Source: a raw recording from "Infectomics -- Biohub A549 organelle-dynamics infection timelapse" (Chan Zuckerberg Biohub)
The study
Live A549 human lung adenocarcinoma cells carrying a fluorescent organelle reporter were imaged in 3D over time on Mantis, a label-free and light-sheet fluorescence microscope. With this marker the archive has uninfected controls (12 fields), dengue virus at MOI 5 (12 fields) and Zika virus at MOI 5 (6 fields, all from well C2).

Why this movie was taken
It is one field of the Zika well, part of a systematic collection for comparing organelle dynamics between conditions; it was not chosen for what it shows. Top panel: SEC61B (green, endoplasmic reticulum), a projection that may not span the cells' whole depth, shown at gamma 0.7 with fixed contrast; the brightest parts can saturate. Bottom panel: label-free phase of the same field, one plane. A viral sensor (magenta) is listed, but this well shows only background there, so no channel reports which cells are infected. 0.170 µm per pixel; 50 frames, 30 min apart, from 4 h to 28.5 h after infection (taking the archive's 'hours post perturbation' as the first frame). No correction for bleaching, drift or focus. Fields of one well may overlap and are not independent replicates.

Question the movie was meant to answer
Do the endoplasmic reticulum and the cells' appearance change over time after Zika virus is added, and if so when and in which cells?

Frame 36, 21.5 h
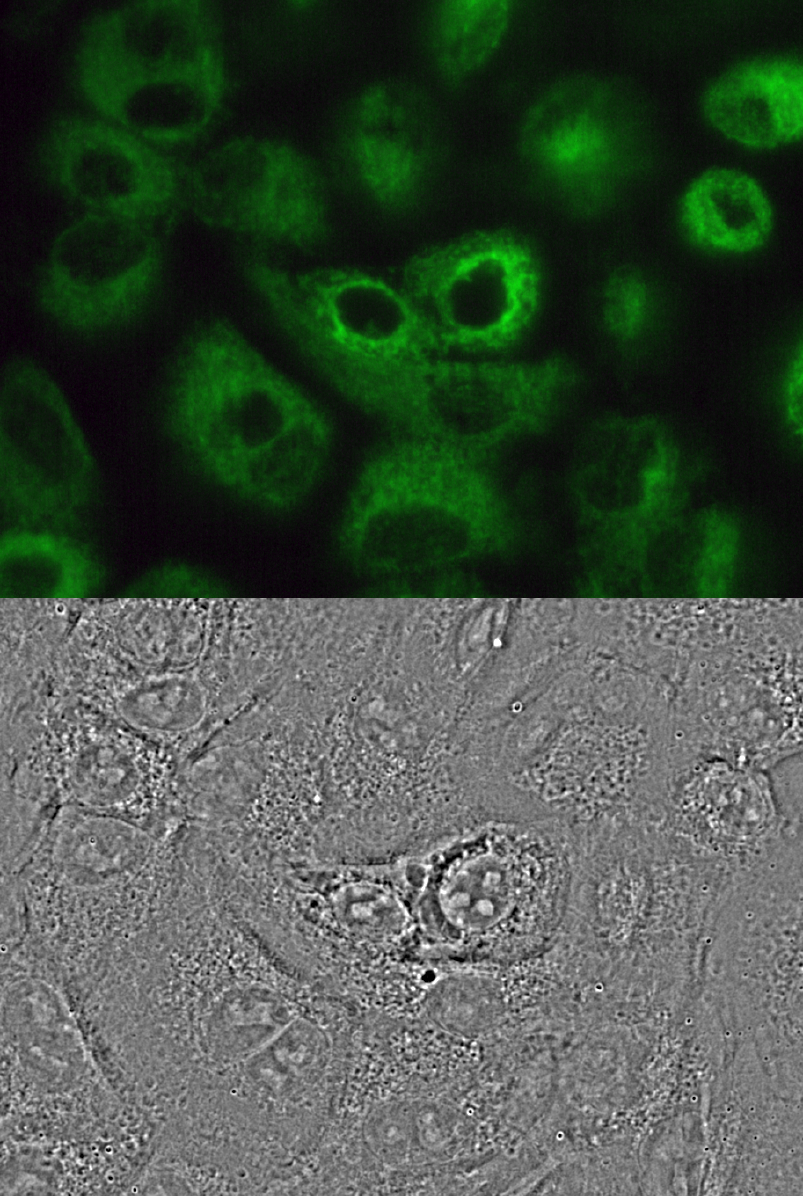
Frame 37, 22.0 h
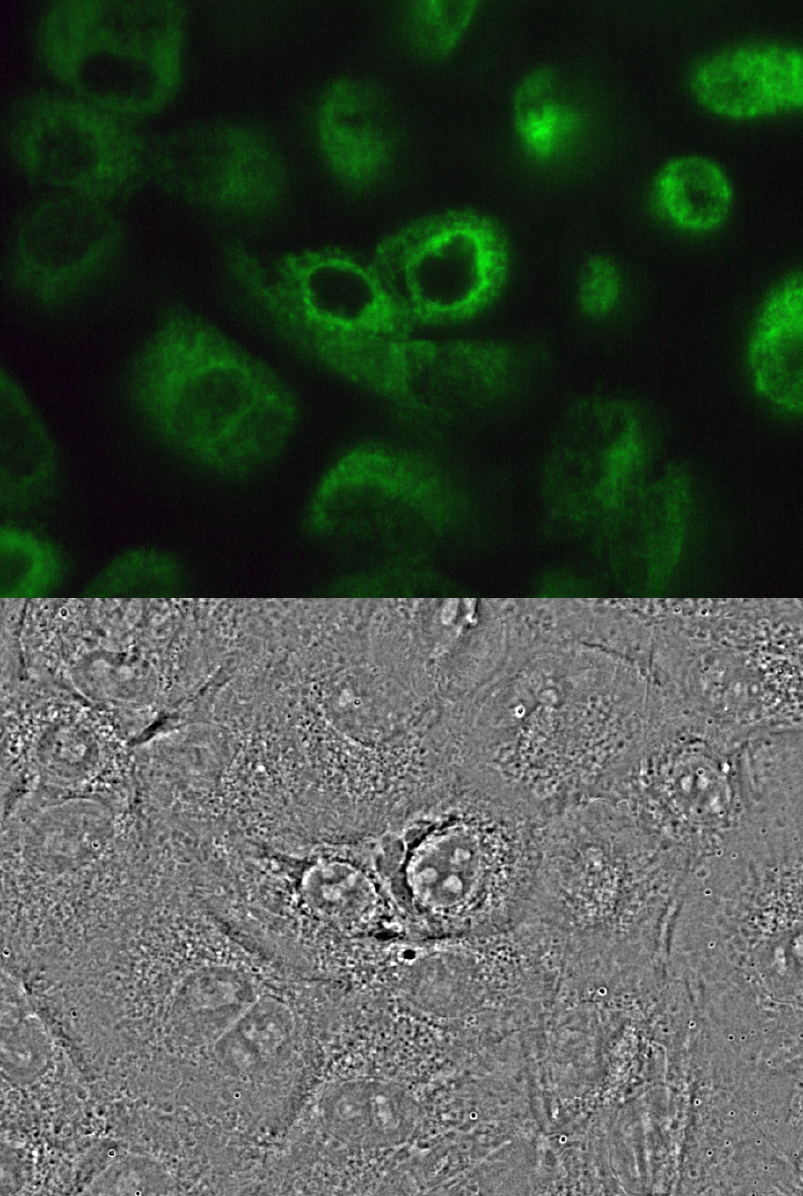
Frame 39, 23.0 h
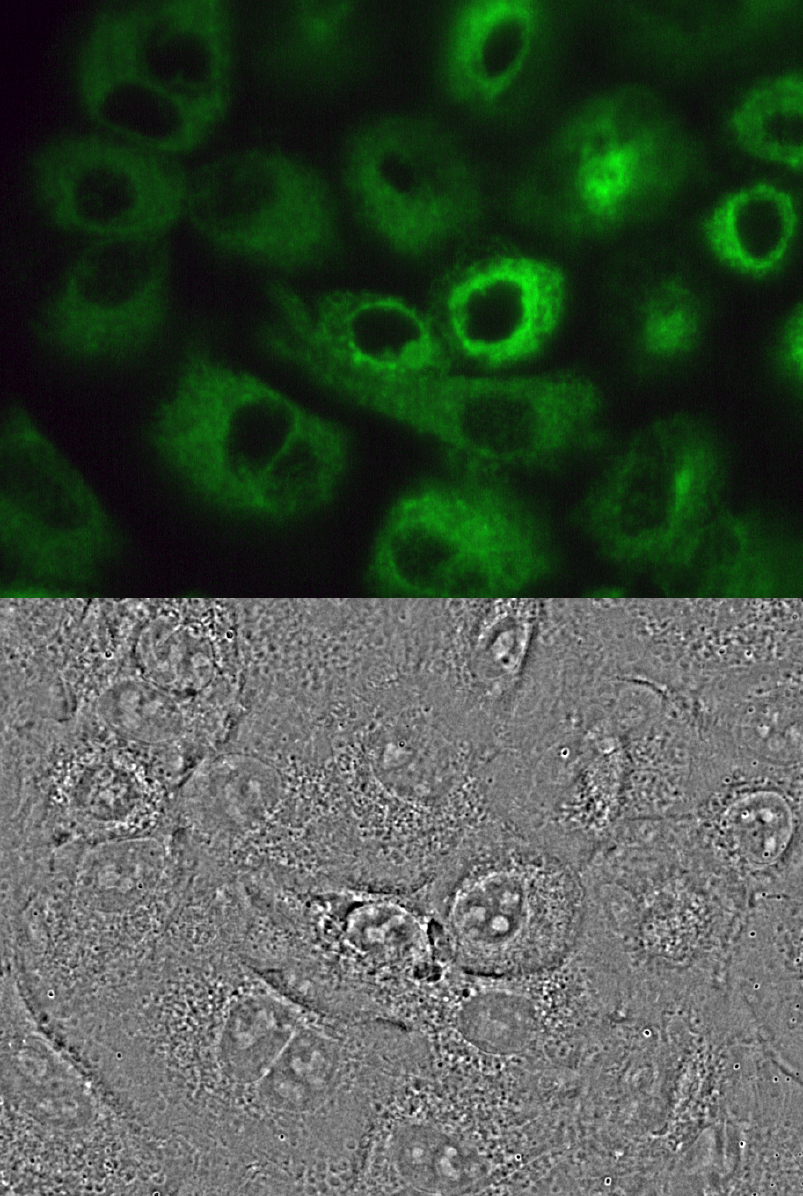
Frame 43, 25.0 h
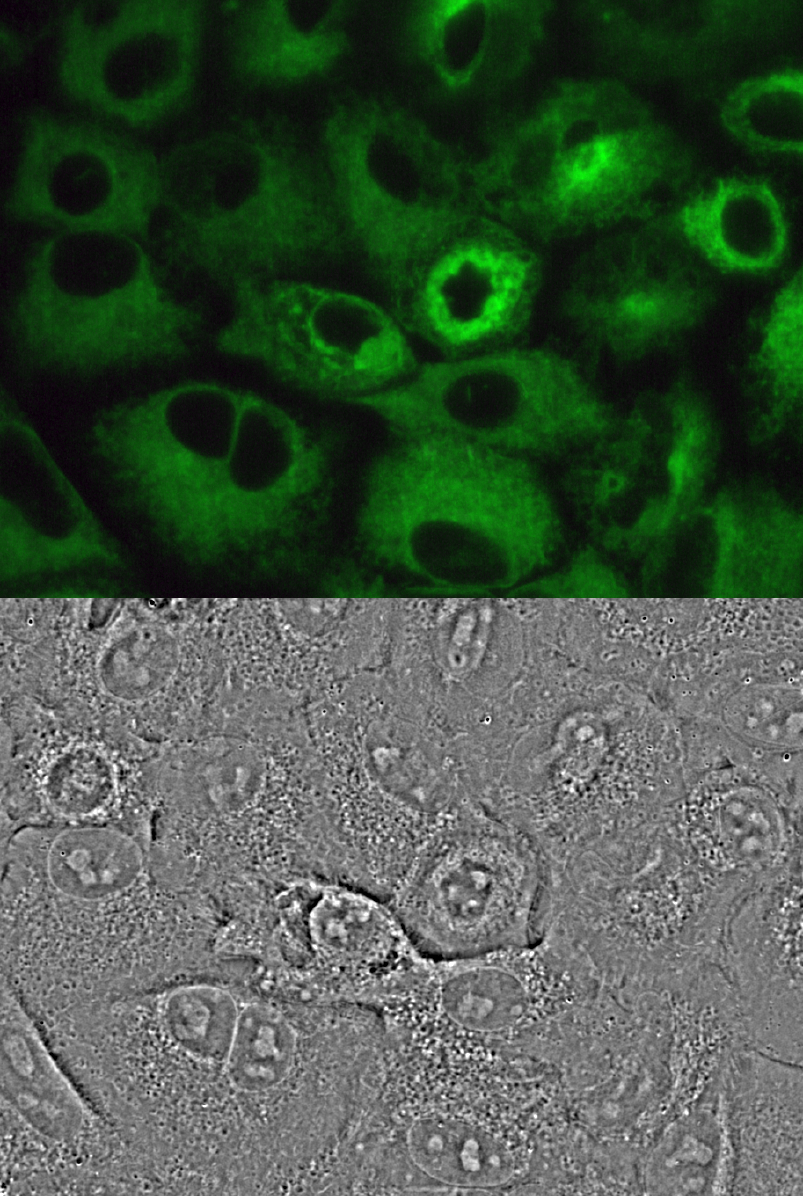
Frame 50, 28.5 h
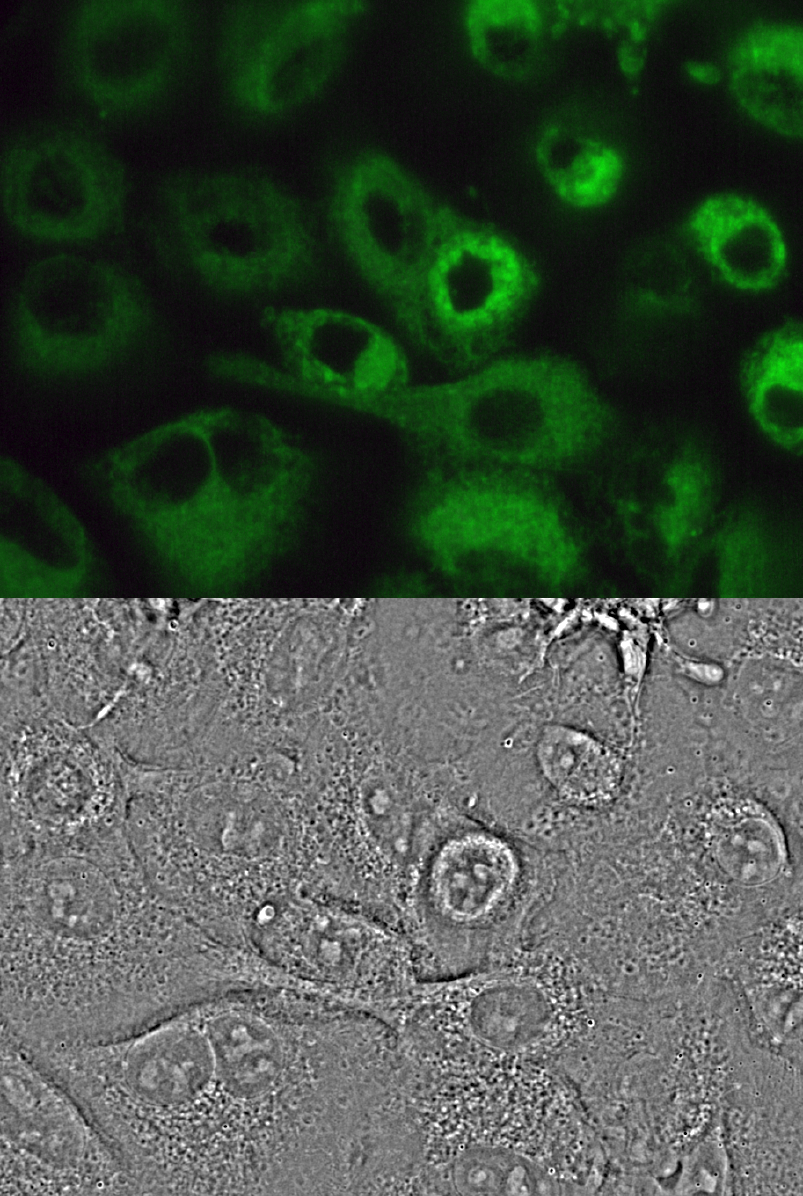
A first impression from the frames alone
The nucleus becomes star-shaped inside a dense ER collar with a sparse outer rim. Seen: the nuclear outline goes from notched at 23.0 h to scalloped at 24.0–25.0 h and stays star-shaped in several later frames, with dense ER filling the indentations. The dense ER forms a collar with a fairly sharp outer limit, beyond which the cell has only faint ER. Neighbouring nuclei stay smooth in the same sections. Inference: the periphery may have lost ER to the centre, with the collar held by a cytoskeletal cage that also dents the nucleus. In other cells Zika is known to rearrange microtubules and intermediate filaments around replication sites. The same nucleus was multi-compartment just after mitosis (12.5–13.5 h), so old lobes could also be reappearing as the cell contracts.

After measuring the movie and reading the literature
A folded nucleus inside a tight ER ring
In 1 cell of a Zika-treated well the endoplasmic reticulum became dense around the nucleus, which looked star-shaped in several sections, but the nucleus was already folded and the single-section pictures cannot show that the ring deformed it.

The tests this finding most needs cannot be run here: no 3D stack, no marker of infection in this well, no cytoskeletal label. What follows concerns one cell.

Seen. The right-hand daughter of a division at about 10-10.5 h shows a dense ER ring around its nucleus with a dim rim beyond. ER just outside the nucleus relative to ER about 5 µm away rises from 2.1 at 20 h to about 5 at 23.5-24 h, then falls to 3-4. There is no clipping, and phase shows a similar granular ring inside a wider cell edge. However, the radius of steepest ER fall was already 8-9 µm before the star and 7-8 µm after, so a collar pulling inward is not shown.

The star is weaker than described. Notches are present at most frames from 18.5 h and folds soon after mitosis. Solidity hardly changes; four of ten late frames fall inside the earlier roughness range, and only frame 47 is extreme for this movie. The section is smaller late in one segmentation (80-91 to 57-76 µm²), but another gave 68-73 at frames 35-36. The step at 23.5-24 h coincides with a plane change. Projection and plane could produce much of it.

Elsewhere, 0 of 5 movies viewed showed the same even collar with a star nucleus. Among tracked nuclei, a steep perinuclear ER profile occurred in 9 of 25 Zika, 2 of 7 dengue and 0 of 16 uninfected tracks; with an irregular nucleus too, 5 of 25, 0 of 7 and 0 of 16. Irregular nuclei alone occurred in 4 of 16 uninfected tracks. One dense control well and overlapping fields forbid a claim about Zika. My evenness cut missed the target; only post hoc was its ring the most even of 11.

Centralised ER in Zika infection is known: PMC10754076 in live cells, PMC7708840 with Sec61beta, and one-sided caged replication vesicles in A549 in PMC13288479. What is left is an even ring around a folded nucleus in 1 cell.

Commitment: flavivirus-type ER centralisation around an already folded nucleus, 45%; mainly geometry and plane, 35%; nonviral stress or contraction, 12%; active denting, 8%. Against denting, notches came before the strong collar and roughness was low when the ER ratio peaked. Infection and fold persistence are inferred; mechanics is untested. The archive's 3D stacks would separate the first two.

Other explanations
1. Mostly geometry (35%): a tall centre on a flat lamella, cut at changing planes through a folded nucleus. For: star onset coincides with a plane change; steep edge was already at 8-9 µm; areas from a check overlap; amplitude fluctuates. Against: ratio about 5 at both frames 40 and 41 despite their different dark fractions. The phase ring does not exclude it. Needs the 3D stack.
2. Cytoskeletal cage or ER pressure denting the nucleus (8%). For: reported cages around ZIKV factories and nucleus (PMC13288479, PMC10766649). Against: notches precede the strong collar, roughness was only 0.057-0.067 when the ratio peaked at frames 40-41, and it was highest (0.164, frame 47) when the ratio was lowest of the late frames (2.98).
3. Contraction, stress or early death not caused by virus (12%). For: compact cytoplasm and vacuolated, retracting phase around frames 33-37. Against: cell edge still spread and nucleoli visible to 28.5 h.
Clipping or splicing: not supported.

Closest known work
Nearest: PMC10754076 (opened, passages): live ZIKV-infected HeLa; ER concentrates in perinuclear main replication compartments from about 16 h, ER network otherwise sparser. Same: ER centralisation and timing. Differs: HeLa, discrete masses, infection verified; formation independent of microtubules and actin. Left as possibly new: only an even ring around a folded nucleus, in 1 cell.
PMC13288479 (opened, passages): A549 with ZIKV/WNV; symmetric perinuclear vesicles become one-sided at the MTOC (about 80% for ZIKV at 24 h), with vimentin and microtubule cages. Differs: fixed, one-sided; no star nucleus in passages read.
PMC7708840 (opened, passages): Sec61beta-GFP, ZIKV; dense central crescent, dim peripheral tubules. Differs: U87, crescent. It also describes high central and low peripheral ER label in mock cells, so a gradient alone is not viral.
PMC10766649 (opened, passages): SUN2 needed for ZIKV-induced perinuclear cytoskeleton gathering; no nuclear-shape result in passages read.
PMC5589054: tried, not in the open collection.
PMC13761373 (abstract opening only): nuclear blebs typically form within 12 h of mitosis; blebs, not inward folds.

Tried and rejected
First tracking jumped to the sister and background before frame 40; those values are discarded. The frame 28 seed missed in a check. Neighbour-nucleus control and several fixed-centre profiles failed. The evenness threshold missed the target. The population screen includes blurred nuclei and misses many cells, so counts are descriptive. Raw data are reduced to one projection of unknown depth at gamma 0.7 without focus or bleaching correction: clipping is excluded beside the collar, but projection and plane changes could produce much of the star and the apparent sharpness of the edge. field_C_2_000000 and 000001 not opened (five-movie limit).

